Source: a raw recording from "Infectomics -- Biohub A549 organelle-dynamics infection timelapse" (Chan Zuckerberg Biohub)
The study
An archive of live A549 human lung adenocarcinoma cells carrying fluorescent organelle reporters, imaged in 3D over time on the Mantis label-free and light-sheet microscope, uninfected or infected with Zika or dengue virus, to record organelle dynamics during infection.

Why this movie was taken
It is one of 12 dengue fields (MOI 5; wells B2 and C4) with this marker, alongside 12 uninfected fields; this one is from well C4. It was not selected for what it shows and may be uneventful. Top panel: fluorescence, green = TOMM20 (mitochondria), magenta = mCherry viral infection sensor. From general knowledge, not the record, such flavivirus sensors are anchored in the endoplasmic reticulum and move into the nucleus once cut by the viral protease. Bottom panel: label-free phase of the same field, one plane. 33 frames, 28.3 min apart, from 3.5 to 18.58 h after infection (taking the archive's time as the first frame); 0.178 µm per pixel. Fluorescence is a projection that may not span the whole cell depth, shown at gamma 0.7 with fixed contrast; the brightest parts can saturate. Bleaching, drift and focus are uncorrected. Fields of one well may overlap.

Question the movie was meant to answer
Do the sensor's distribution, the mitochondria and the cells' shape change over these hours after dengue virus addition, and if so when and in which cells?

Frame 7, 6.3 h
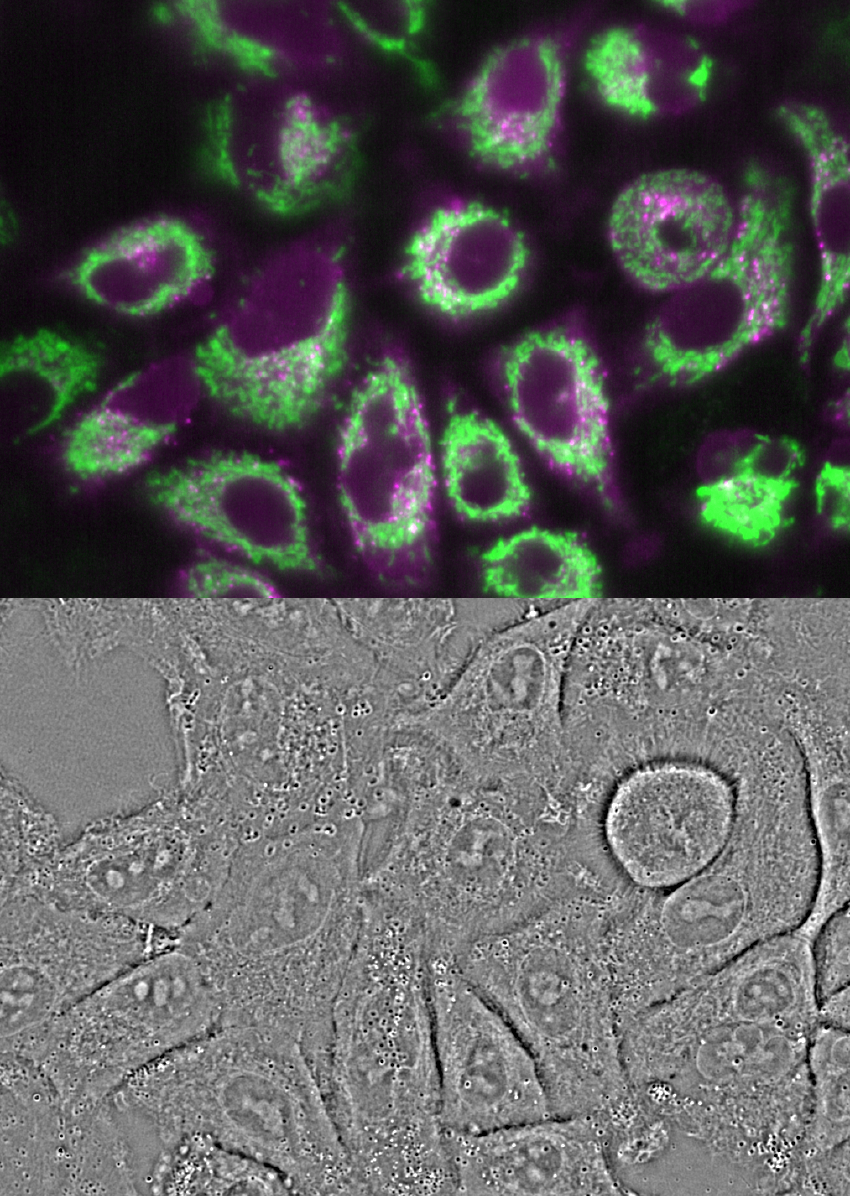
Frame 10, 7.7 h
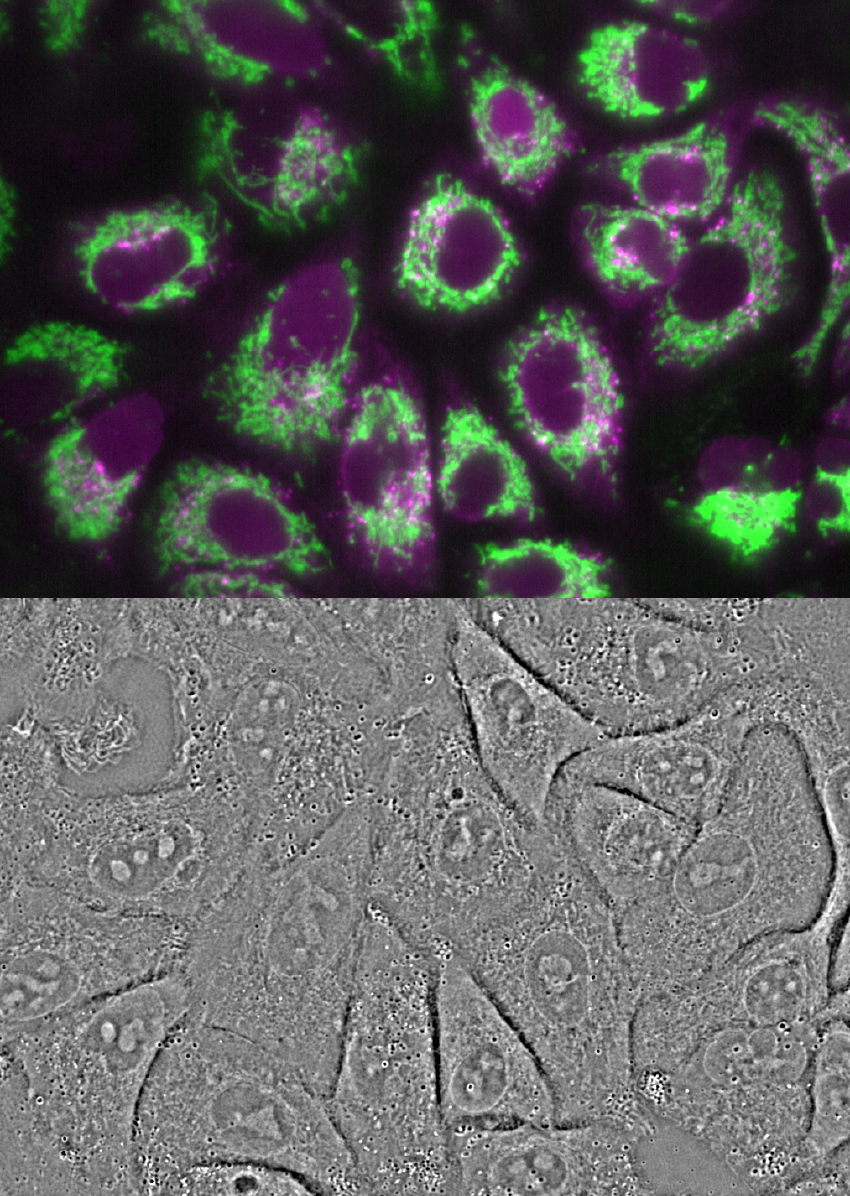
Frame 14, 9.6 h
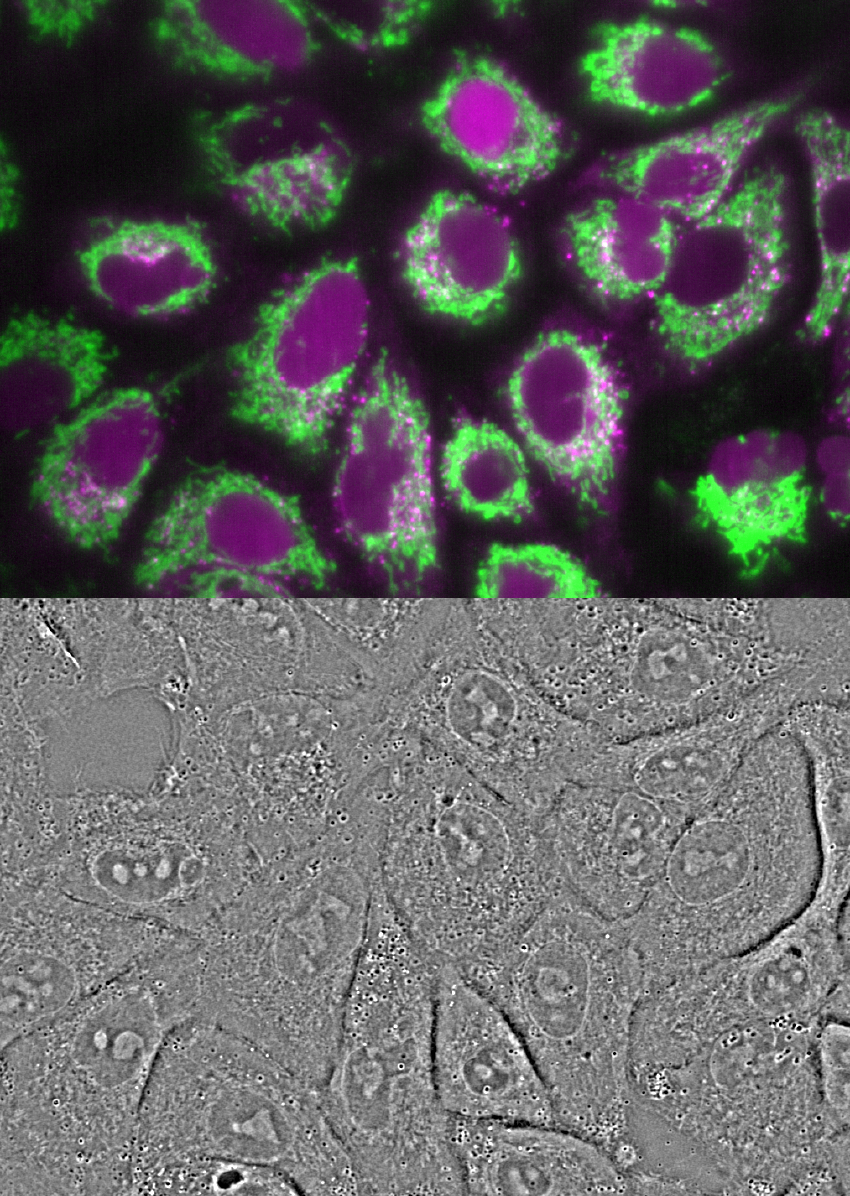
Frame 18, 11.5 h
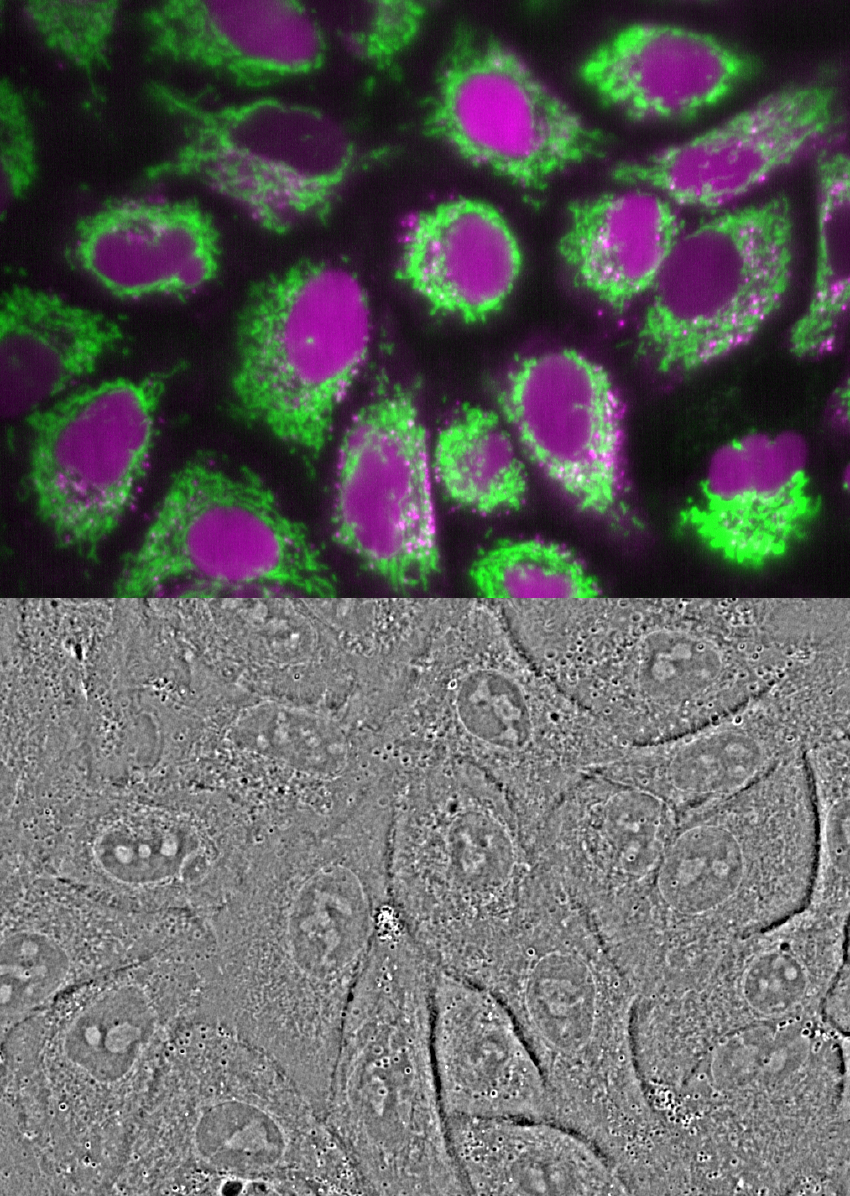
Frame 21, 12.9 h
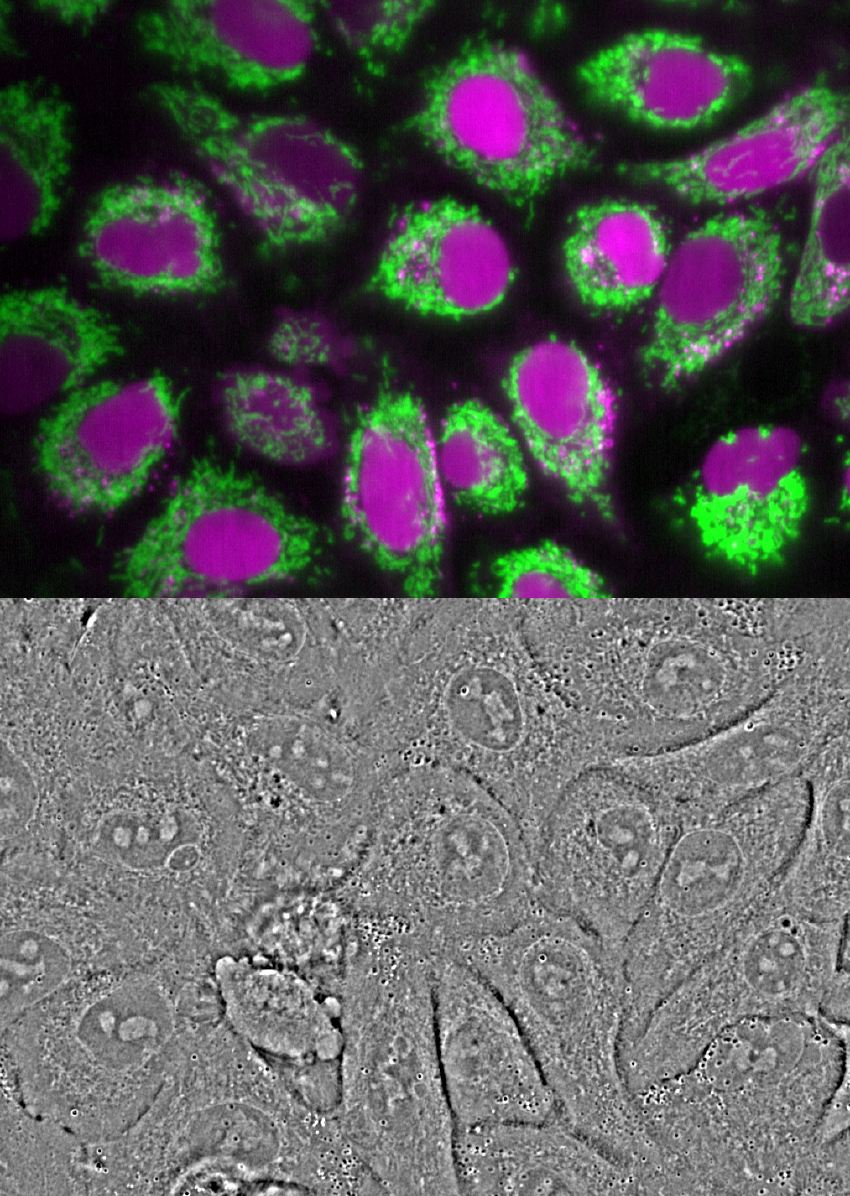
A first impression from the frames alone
A probable micronucleus concentrates freed mCherry beyond its own main nucleus, and the excess grows. Seen: a round body, outlined in phase and filled with diffuse mCherry, stays beside the nucleus for about 12 h. It begins near the main nucleus in brightness and is roughly twice as bright from about 15.8 h. Established: micronuclei often import poorly or rupture, which would predict a dimmer body. Inference: this one is intact and import-competent, and perhaps retains mCherry better through few or abnormal pores, weak export or little chromatin volume. Because projection usually favours the thicker main nucleus, the excess is harder to dismiss. The infection sensor may therefore also serve as a live readout of micronuclear integrity.

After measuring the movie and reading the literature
A micronucleus looks brighter than its main nucleus
In one cell of a dengue-exposed field, a small body that is probably an extra nucleus left over from cell division fills with the freed red infection sensor and, about ten hours later, becomes within roughly 90 minutes about twice as bright as the main nucleus in a flattened image, which may partly or wholly reflect a change of shape.

The test that would decide this, concentration in the raw 3D stack, could not be run; nor could stains for DNA, lamina or pores. The claim rests on one body in one cell, and of three small nuclear bodies measured in the sensor-positive fields only this one clearly outshone its nucleus.

What is seen is clear. A cell divides at about 4 h. Its upper daughter carries a small round body beside the nucleus which, at 4.9-5.4 h, already has a rim of the ER-anchored sensor like that of the nucleus. Phase shows a thin nuclear-type outline in most later frames, mitochondria are largely excluded, and body and nucleus fill together as sensor is released. This fits an intact micronucleus, by inference.

With the display gamma undone, the body is slightly brighter than its nucleus for hours (1.19 +/- 0.05, frames 16-24), rises to 1.95 in three frames (14.3-15.8 h), then holds at 2.12 +/- 0.18. Against the brightest patch of the nucleus it still goes from 1.09 to 2.03. The body is unsaturated, and within-frame ratios remove bleaching and lamp drift. So the first reader was right about the brightness, with two corrections: the body is visible from frame 4, and the excess is a step, not steady growth.

Whether it concentrates mCherry is open. The step coincides with the body leaving the nucleus and becoming sharply round. The projection could produce this: rounding up, or moving fully into the projected slab, brightens a body at unchanged concentration, and a 5-6 um sphere can be as thick as a spread nucleus. The reader's argument that projection favours the nucleus is therefore weak. Totals disagree. Signal in a fixed disc rises (8.4 at frame 24, 9.7-9.9 just before, 13.9 at frame 27), but fitted amplitude times area shows no clear gain, and the fitted radius shrinks at the step. Both are contaminated by the touching nucleus. Geometry alone would need a nucleus about half as thick as the body. I give geometry alone about 0.5 and some real excess about 0.45.

It is not a rule: a body in a notch of a neighbouring nucleus was dimmer (0.76, 0.71), and one in field_C_4_002000 gave 0.82-1.09. Uninfected fields cannot test it, and no role of dengue beyond releasing the sensor is shown.

The record has no paper. Intact micronuclei keeping nuclear reporters, and ruptured ones losing them, is an established assay (PMC12129451; also PMC8605325); its ratio plot, which I could not view, may already contain values above one. What remains new is at most one time course of a stepwise apparent excess.

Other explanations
1. Geometry alone: a flattened, overlapped or partly out-of-slab body rounds up or moves fully into the projected depth. For: timing with separation; shrinking fitted radius; no clear gain in fitted-disc sum; projection depth and type unknown. Against: the main nucleus would need to be about half as thick as the 5-6 um body; the body stays visible in the same phase plane, although its outline is partial in frames 22-24. About 0.5 as the whole explanation of the excess (the body would still be a micronucleus).
2. Nuclear bleb or lobe joined to the nucleus. For: touches the nucleus in frames 9-25. Against: a separate ringed body is already seen in frames 4-7 and a dip or gap separates them in frames 31-33. About 0.05.
3. Lysosome, vacuole or engulfed fragment holding acid-stable mCherry. Against: dim ringed body from mitotic exit that follows the nucleus for about 10 h, nucleoplasm-like phase texture. About 0.05. No marker excludes it.
4. Saturation, gamma, bleaching or lamp drift: excluded as causes (no saturation in the body, gamma inverted, within-frame comparison). Focus drift is not excluded.
5. A general property of small nuclear bodies: counts speak against it, 1 of 3. The notch body in a neighbouring cell gave 0.76 and 0.71, the C_4_002000 body 0.82-1.09.

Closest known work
Nearest: PMC12129451 (opened by passages). RPE1 and U2OS cells with H2B-emiRFP703 and 3xDendra2-NLS; intact micronuclei keep the nuclear reporter, ruptured ones are very dim (cut-off 0.16 of the nucleus), and micronucleus:nucleus ratios are plotted for 179 intact and 113 ruptured cases (Figure 1-figure supplement 3c). That plot could not be viewed and may already contain ratios above 1. Same: nuclear reporter as readout of micronuclear integrity. Differs: no viral sensor, no step in time in the passages read.
PMC8605325 (opened by passages): almost all micronuclei appear able to import 3xGFP-NLS; size correlates with lamin B1 and pore density. Differs: no time-resolved excess in passages read.
PMC6505630 (opened by passages): PtK1 micronuclei without the rupture or transport defects of other cells, though transport may be partly impaired. Differs: no excess in passages read.
PMC8080619 (review, opened by passages): poor pore assembly and defective import on lagging chromosomes, the opposite expectation.
PMC9640912 (not opened, abstract): dengue-protease-cleaved live ER reporter; abstract does not mention micronuclei.
PMC7354628 (not opened, abstract): evidence that dengue/Zika NS2B3 protease cleaves nucleoporins; a possible, untested link.
Left as new: at most one time course of a step in apparent excess, seen with a viral protease sensor.

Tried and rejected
Tests the claim needs but that could not be run: 3D concentration from the raw stack; DNA, lamin, pore and cGAS stains; photobleaching; a sensor-released uninfected control.
Automatic search for small smooth round mCherry bodies: recovered the known body (frames 24-33) and the C_4_002000 body; most other hits were puncta, edge nuclei, lobes or, in controls, ER patches (inferred mostly from size and position, not each inspected), and it missed the notch body, so no frequency is claimed.
Disc-versus-sphere fits to decide the projection type: inconclusive; the fitted-disc sums went against a net gain of signal.
Background-subtracted ratios before frame 14: unstable because of ER haze.
Nuclear segmentation at frame 16: picked up perinuclear sensor, not used.
Searches for hyperaccumulation in micronuclei: no report found among the hits.

